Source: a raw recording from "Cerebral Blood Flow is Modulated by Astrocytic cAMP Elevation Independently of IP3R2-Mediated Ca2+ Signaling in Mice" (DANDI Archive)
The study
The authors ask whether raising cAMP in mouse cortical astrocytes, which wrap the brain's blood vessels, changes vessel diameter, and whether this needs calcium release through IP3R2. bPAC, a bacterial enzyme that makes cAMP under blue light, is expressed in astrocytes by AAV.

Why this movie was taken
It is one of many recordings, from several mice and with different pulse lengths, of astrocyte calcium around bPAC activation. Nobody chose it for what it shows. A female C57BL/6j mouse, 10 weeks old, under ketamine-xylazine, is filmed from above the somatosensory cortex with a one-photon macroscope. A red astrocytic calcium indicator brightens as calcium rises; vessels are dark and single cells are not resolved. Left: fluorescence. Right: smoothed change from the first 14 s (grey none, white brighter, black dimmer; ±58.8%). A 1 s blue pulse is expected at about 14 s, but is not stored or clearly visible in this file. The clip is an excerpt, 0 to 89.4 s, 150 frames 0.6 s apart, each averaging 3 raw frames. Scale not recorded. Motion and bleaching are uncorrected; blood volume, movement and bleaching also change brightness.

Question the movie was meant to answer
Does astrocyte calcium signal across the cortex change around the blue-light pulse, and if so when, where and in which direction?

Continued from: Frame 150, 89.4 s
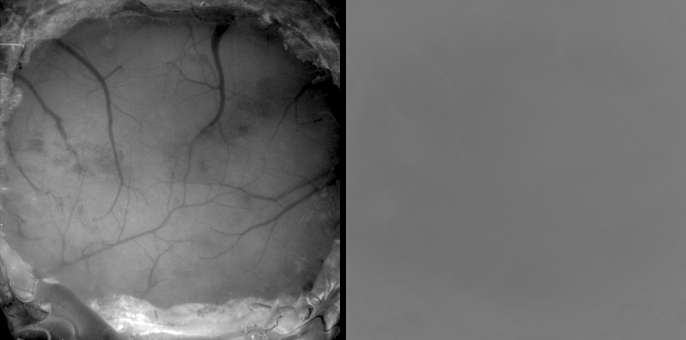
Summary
Cortical astrocytes store calcium in the endoplasmic reticulum, release it through channels such as IP3R2, and clear it with pumps. Here bPAC should raise cAMP in these cells under blue light, while the indicator reports only calcium.

Until about 13.2 s the pooled signal was flat. At 14.4 s cortex, vessels and the non-cortical rim brightened together by about a tenth, probably from the pulse's light; the rim fell back by 15.6 s. From 15.0 s an additional rise followed living cortex, averaging nearly two fifths above baseline by 15.6 s and cresting at about 16.2-16.8 s near half above baseline. The range ran from just under 40% on one side to clipping near 59% around the side trunks. No front crossed the window, so a shared trigger fits better than a relayed wave.

Most tissue declined together from 17.4 s, consistent with fading release and pumping. The centre was about a sixth above baseline by 22.8 s, just under a tenth at 35.4 s and a twentieth at 45.6 s. The tail fell partly in small steps, crossed baseline at about 75 s and ended nearly 6% below it. The visible pial trunks kept their calibre to within a few percent.

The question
Partly answered. The astrocyte signal changes around the expected pulse: it rises across nearly all exposed cortex from about 15.0 s, crests near 16.2-16.8 s, and is about four fifths recovered by 35 s. The flat 0.0 s map, bright 15.6 s map and fading 20.4 and 45.6 s maps show this. The upper cortex and tissue around the side trunks respond most strongly. The final darkening is steeper than the almost flat pre-pulse drift, so steady bleaching alone does not explain it, but it does not establish a calcium decrease.

Exact onset is uncertain because the pulse is unrecorded and the 14.4 s brightening includes the rim. Cause is also unresolved. cAMP-driven calcium release is plausible. Indicator photoactivation remains possible, since some red sensors brighten under blue light without calcium (PMC4846379). However, the cortex kept rising after the added light faded, and a 200 ms pulse in the same mouse gave a similar peak, which a purely dose-dependent light effect would not predict. IP3R2 is untested.

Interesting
1. The surround of the broken-looking trunk end is not distinctly brightest at 15.6 s but leads from 18.0 s, then decays by the same fraction as its neighbours. Slower clearance is therefore unlikely; local astrocytes probably reach a higher or slightly later peak, hidden by clipping, perhaps from dense expression near an injection or from injury. Moderate confidence in the larger response, low in the cause. Test with unclipped traces, repeat pulses and GFAP staining.

2. The rounded patch rises less and stays darker than its neighbours through 20.4 s, and it also lags in the same mouse's other recordings. Sparse indicator or bPAC, damaged tissue or constant non-calcium fluorescence could explain it. High confidence in the difference, low in the cause. Test with two-photon imaging and histology of both proteins.

3. The fast fall gives way to a slow tail between about 24 and 60 s. The rim nears baseline by 57 s while cortex stays about a twentieth above it, so a field-wide light offset is not the main reason. Lingering cAMP could sustain weak release, but indicator kinetics could contribute. Moderate confidence in the tail, low in the mechanism. Test with a cAMP sensor, indicator-only mice and IP3R2 knockouts.

